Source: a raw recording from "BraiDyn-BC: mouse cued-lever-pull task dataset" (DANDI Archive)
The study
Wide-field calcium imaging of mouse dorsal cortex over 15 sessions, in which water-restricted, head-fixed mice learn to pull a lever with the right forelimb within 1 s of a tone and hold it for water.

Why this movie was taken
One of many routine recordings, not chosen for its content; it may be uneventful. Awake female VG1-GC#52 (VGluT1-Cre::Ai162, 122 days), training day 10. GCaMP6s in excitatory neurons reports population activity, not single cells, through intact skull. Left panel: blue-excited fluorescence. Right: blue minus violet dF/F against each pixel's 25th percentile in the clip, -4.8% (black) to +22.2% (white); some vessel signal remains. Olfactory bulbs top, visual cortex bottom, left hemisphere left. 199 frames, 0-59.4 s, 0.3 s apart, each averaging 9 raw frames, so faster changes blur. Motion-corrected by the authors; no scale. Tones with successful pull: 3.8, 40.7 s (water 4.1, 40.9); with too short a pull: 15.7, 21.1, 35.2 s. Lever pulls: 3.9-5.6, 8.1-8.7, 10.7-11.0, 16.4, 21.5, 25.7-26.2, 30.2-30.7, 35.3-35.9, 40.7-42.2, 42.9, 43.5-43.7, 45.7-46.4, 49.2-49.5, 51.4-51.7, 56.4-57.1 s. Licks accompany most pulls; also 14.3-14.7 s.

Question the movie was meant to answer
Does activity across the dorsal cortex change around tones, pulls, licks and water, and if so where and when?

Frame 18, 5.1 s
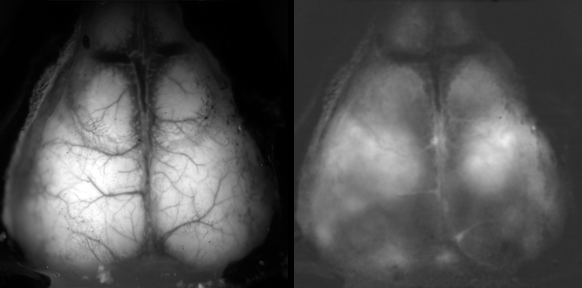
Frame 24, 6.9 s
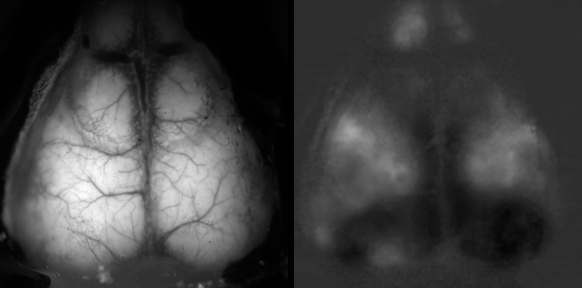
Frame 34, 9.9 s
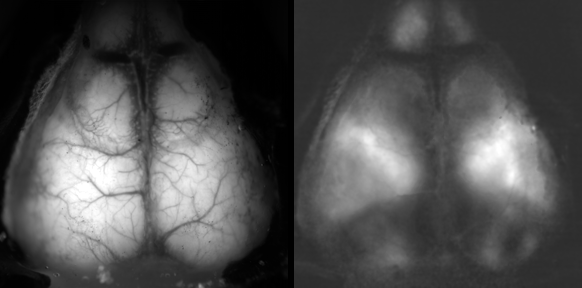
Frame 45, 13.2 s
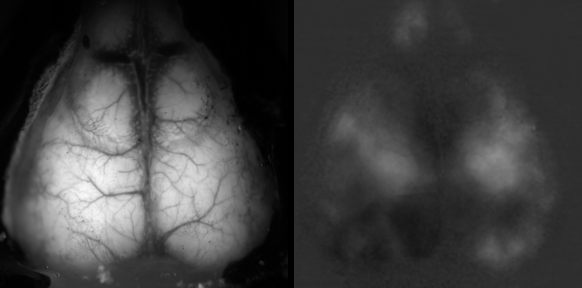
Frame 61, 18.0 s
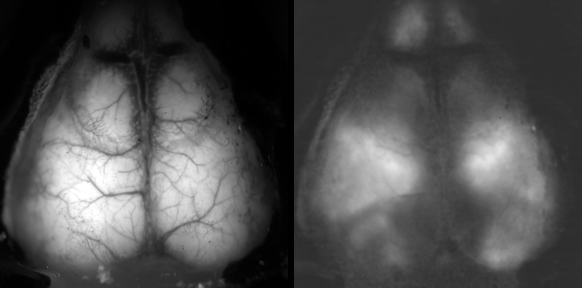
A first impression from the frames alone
Both rewarded trials, but not the failed ones, follow a bilateral frontal flare over deeply silent limb cores. At 2.7-3.3 s and 38.7-39.3 s, frontal motor cortex is raised on both sides while the limb/trunk cores are near their darkest. The maps at 3.3 and 39.0 s look strikingly alike. A tone with a successful pull follows about 1 s and 2 s later (3.8 and 40.7 s). Before the failed tones the state differs: the limb cores had just been active before 15.7 s, they were only mildly low with weak frontal activity at 20.1 s before 21.1 s, and frontal cortex was only just above baseline at 34.5-34.8 s before 35.2 s. This may be a prepared or withholding state that favours a sufficiently long pull (inference). With two successes and three failures it could easily be chance, and residual blood signal may deepen the dark cores.

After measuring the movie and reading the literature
Frontal flare before some rewarded tones; meaning unsettled
In this clip the front of a mouse's cortex lit up on both sides while its limb areas were quiet shortly before both rewarded tones and none of three failed ones; across four clips this preceded 8 of 14 rewarded tones, but it also happens in resting mice, and whether it helps the mouse succeed could not be tested.

What the claim needs most, a comparison of rewarded and failed tones beyond this clip, cannot be run: no other opened clip lists a failed tone. So the proposed benefit for hold success rests on two successes and three failures.

What is seen. Before both rewarded tones, and none of three failed ones, frontal cortex rose on both sides (7.6% at 2.7 s, 5.0% at 39.3 s) while the limb cores were at their lowest corrected level. The flare is in the blue-only signal and the image does not move; averaging to 0.3 s and the percentile baseline would not create it. Two details fail: the maps at 3.3 and 39.0 s correlate at only 0.37, and the deep limb silence is partly made by the violet subtraction and no deeper in blue-only signal than before failed tones or uncued pulls. Limb quiet also follows from the task, since any pull postpones the tone; seven quiet bouts led to two rewarded tones, two failed tones and three uncued pulls.

That leaves the frontal flare. It is not confined to reward: at rest it occurred 8 times in the same mouse, never within 2.5 s before a pull, and 14 times in another, although the resting map in this mouse is more lateral. Six of 14 rewarded tones lack it, including both in the same mouse on day 15.

The evidence against dismissing it came late. With windows ending before the tone, a flare preceded 8 of 14 rewarded tones, 0 of 3 failed tones and 1 of 18 uncued pulls after more than 3 s without a pull; without this clip, 6 of 12 and 1 of 15. Peak frontal signal differed between rewarded tones and uncued pulls within movies (p=0.003; 0.021 without this clip). But five of the six replicates are one mouse, the difference loses significance without it (p=0.15) or with known intervals only (p=0.16), tests were post hoc, and each clip starts shortly before a rewarded tone. This comparison separates waiting from early pulling, and says nothing on success against failure.

My commitment: a real, ordinary frontal event during waiting or rest, perhaps with small unseen movement, more frequent before rewarded tones in two of three task mice. Cause and effect on performance are untested. The source passages read do not report it. The nearest paper opened, PMC9671502, describes motor cortex inhibition and reduced movement before lever pulls; the frontal rise before a cue is what remains. A preprint abstract on cue-time cortical phase and pulling may already cover it.

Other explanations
A. Readiness that raises hold success (about 12%). For: 2/2 v 0/3 here. Against: 6 of 14 rewarded tones lack it; pre-pull contrast does not predict pull duration after >3 s gaps (rho 0.60 p=0.15, 0.09, -0.18, 0.32; duration is a weak proxy). Success effect untested.
B. Waiting or anticipation of a roughly timed tone, independent of success (about 35%, overlaps my reading). For: 8/14 rewarded tones v 1/18 uncued pulls. Against: absent before 0/3 failed tones at similar waits and 0/2 same-mouse day-15 tones; common at rest.
C. Unlisted small movement such as whisking or paw adjustment (about 35%, overlaps my reading). For: load sensor 0.3-0.4 in those 2 s bins against a 0.1-0.2 floor (record). Against or untested: no video available here.
D. Pure chance (about 20%). For: 1/10 within clip, only 2 other mice replicate to different degrees. Against: a check comparison without this clip, p=0.021.
E. Artefact of subtraction or motion: rejected for the frontal flare, accepted in part for limb darkness. Percentages overlap.

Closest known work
PMC9671502 (opened, passages), nearest: wide-field imaging of self-initiated lever pulls; motor cortex inhibited from about 5 s before pulls, body movement reduced before pulls, limb somatosensory cortex generally most informative. Same: sensorimotor quiet before rewarded pulls. Left as new: a brief frontal rise over quiet limb cores before a cue, and any link to outcome, which is untested.
PMC13738511 and PMC13746218 (opened, abstract only): phase of a resting cortex-wide rotational mode at the cue predicts whether the mouse pulls the lever. Same: pre-cue state predicts response. Differs: pull v no pull, maps not visible; it could already cover this.
PMC8285666 (opened, passages): frontal excitation with orofacial suppression that helps withhold licking. Differs: cue-evoked, licking.
PMC12871110 (opened, passages): cortical motifs before spontaneous forepaw movement; no task outcome.

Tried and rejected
Motion (<=0.05 px): rejected. Violet subtraction: rejected for the flare, partly accepted for limb darkness. Display floor: >5% of left limb-core pixels clip at black in frames 11-13 and 130-132, but also 96-101 and 116, so depth is truncated and not specific. Temporal averaging: 0.3 s bins cannot make a flare but blur onset; a first enrichment test (24 of 27 event frames before rewarded tones) let bins overlap the tone, so it was replaced by windows ending before it. 25th-percentile baseline: shared by all times of a clip, so it shifts levels and the >2%/<0 cut-offs but not the order of trials. Excerpting: each task clip starts about 4 s before a rewarded tone; for those four tones the previous pull is unseen, and 3 of 4 have the flare, which inflates the count. My first draft's 5 of 12 came from a template with no check against uncued pulls; a check supersedes it (6 of 12). Different mice were not spatially registered. Pull duration is a weak hold measure: the failed pull at 35.3-35.9 s lasts 0.6 s while water comes about 0.2 s into rewarded pulls, so listed pulls may be merged (inference). Tests not possible here: failed trials of other sessions, whole 30 min recordings, videography.

